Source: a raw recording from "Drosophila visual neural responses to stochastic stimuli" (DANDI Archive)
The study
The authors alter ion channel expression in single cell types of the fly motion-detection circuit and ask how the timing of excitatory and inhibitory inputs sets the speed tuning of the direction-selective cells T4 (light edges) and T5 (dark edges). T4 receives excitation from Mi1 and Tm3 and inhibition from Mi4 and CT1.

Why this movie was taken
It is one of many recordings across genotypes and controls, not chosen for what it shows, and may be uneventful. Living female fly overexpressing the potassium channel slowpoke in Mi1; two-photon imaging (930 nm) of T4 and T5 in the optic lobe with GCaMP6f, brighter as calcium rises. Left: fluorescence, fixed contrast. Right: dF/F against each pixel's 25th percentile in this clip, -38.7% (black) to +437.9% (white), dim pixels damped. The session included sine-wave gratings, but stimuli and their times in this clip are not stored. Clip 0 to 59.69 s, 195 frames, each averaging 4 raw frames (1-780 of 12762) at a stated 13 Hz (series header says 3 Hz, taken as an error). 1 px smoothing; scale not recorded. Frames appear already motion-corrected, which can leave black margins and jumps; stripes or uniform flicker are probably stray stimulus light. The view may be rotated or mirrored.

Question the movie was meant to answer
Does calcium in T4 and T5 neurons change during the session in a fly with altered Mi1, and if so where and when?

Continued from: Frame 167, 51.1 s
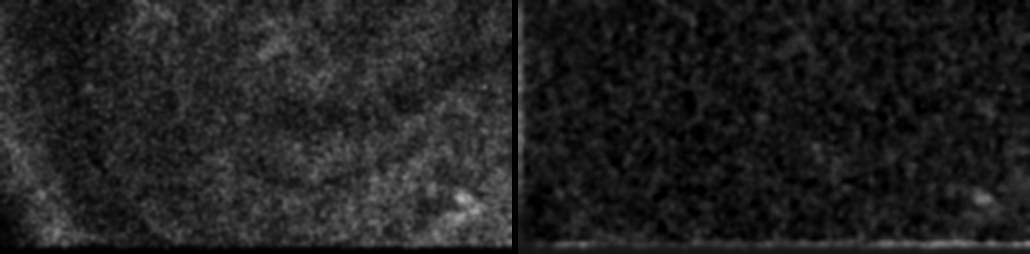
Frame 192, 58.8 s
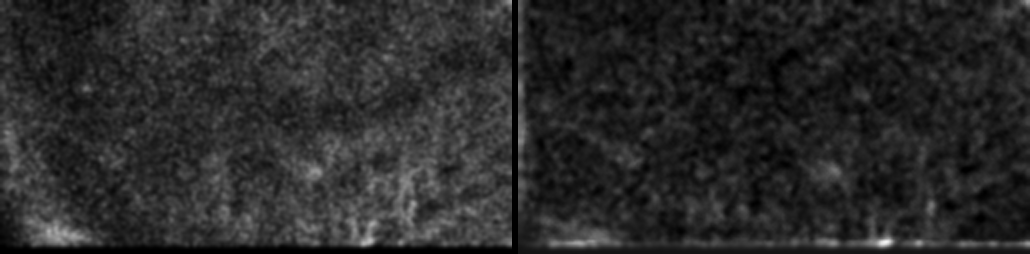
T4 and T5 neurites stay near rest for about 6 s, then several separate groups brighten weakly together by 58.8 s as the screen light rises again. The field-wide light begins to climb at about 57 s, as it did before the first sweep. GCaMP6f rises at the lower end of the far band, in a compact spot within the near tissue, and in thin branched strands running inward from the lower border; dF/F exactly at that border is unreliable. Similar weak, scattered rises in the far band and near tissue accompanied the light at 9.8 to 10.5 s, with a spot in nearly the same place as the compact one now. The gap punctum and oblique gap remain in position, so local calcium entry is plausible.

The four sweeps so far began 9 to 13 s apart, alternately with rising and falling light, so timed visual edges explain them better than movements of the fly. None of this can be tied to slowpoke in Mi1.

The corner group seen at 51.1 s fades where it stood over the next 2 to 3 s, with a small spot left at 53.5 s. A streak at the punctum's place at 52.3 s is brief.

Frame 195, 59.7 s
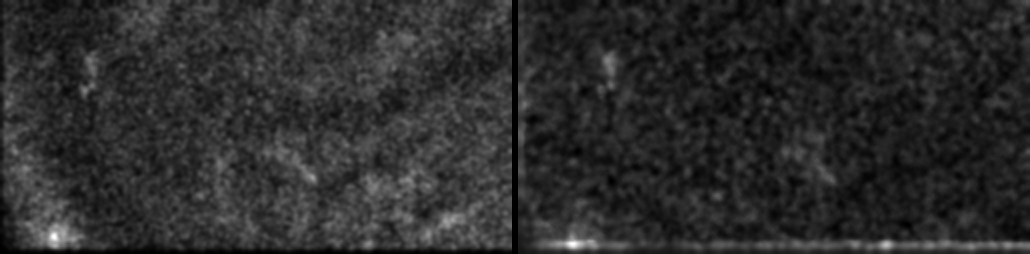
The T4 and T5 activity that began at 58.8 s stays small and local to the end of the clip, and it resembles what preceded the first sweep. One group of neurites in the near tissue peaks at 59.1 s, where GCaMP6f brightens into an oblique cluster, then dims over about 0.6 s to a thin streak in roughly the same place. This fits brief calcium entry followed by clearance. The fine strands at the lower border change shape and fade, so they may be processes near the edge of focus, and a weak patch across the oblique gap is also short-lived.

No front travels onward, but the screen light is still climbing when the clip stops. In the first sweep the front began about 2.5 s after the light started to rise, so a new one would only be due about now. An elongated, two-part process at the gap punctum's place at 59.7 s looks like the streak seen there at 11.1 s, one frame before the first front's arc. It could be the start of a fifth sweep, but this is a guess.

The lower end of the far band stays bright and narrows to a spot, but its dF/F at the border is unreliable. The role of slowpoke in Mi1 remains untested here.

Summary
T4 and T5 cells respond to moving light and dark edges respectively. From other work, T4 and T5 terminals with the same preferred direction share one of four lobula plate layers (PMC5582866), each a map of visual space. Mi1 helps excite T4, so extra slowpoke potassium channel there could shift T4 timing.

Here GCaMP6f reports four travelling calcium fronts separated by quiet periods. After weak scattered rises at 9.8 to 10.8 s, one front runs from beside the far band, past the oblique gap, to the view's edge (11.4 to 14.2 s), and a second repeats this path (23.7 to 25.8 s). A third (33.2 to 35.4 s) and a fourth (45.5 to 47.7 s) run inward the other way. The far band and a group across the gap also respond. A field-wide light, mostly added evenly and so probably stray screen light, rises at 9 to 12 and 33 to 35 s, stays high, falls at 20.5 to 29 and 44.5 to 50 s, and rises again from 57 s.

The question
Yes. Calcium changes in neurites along the oblique gap, in the far band and across the gap, chiefly during the four fronts; compare 7.7 or 29.8 s with 12.9 and 33.8 s. Fronts one and three come with rising light, probably bright edges driving T4; two and four with falling light, probably dark edges driving T5. Quiet tissue hardly shifts meanwhile, so brain movement does not explain them. The roughly 40% field-wide dF/F at 14 to 20 and 36 to 45 s should not be read as calcium; border dF/F is unreliable. Two genetic control flies show fronts at the same times and in the same directions, so the sweeps do not need altered Mi1. One clip per fly, without the recorded stimulus, cannot reveal an effect of slowpoke on timing or speed tuning, and the movie does not separate T4 from T5 directly.

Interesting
First, direction sorts the fronts in space. Outward fronts share a strip deeper in the band and inward fronts a parallel strip nearer the gap, whatever the light's polarity. Two adjacent layers with opposite preferences, each receiving T4 and T5, would do this. Confidence is fairly high for the two strips, moderate for the layers. Layer-restricted drivers and edges of known direction would test it.

Second, weak patches precede the first front as the light rises, and a spot in nearly the same place returns at 58.8 to 59.4 s under the next rise. Perhaps the edge reaches parts of the visual field outside this plane first. Confidence is moderate in the recurrence, low in its cause. The logged stimulus position would settle it.

Third, some sites respond slowly: the group across the gap stays raised while the screen is bright, and a tapered process and a corner group brighten for about 3 s as it darkens (21.5 and 48.3 s). Sustained light or dark preference could explain this, as could local focus changes. Confidence is low. Long light and dark steps with a calcium-insensitive second label would test it.

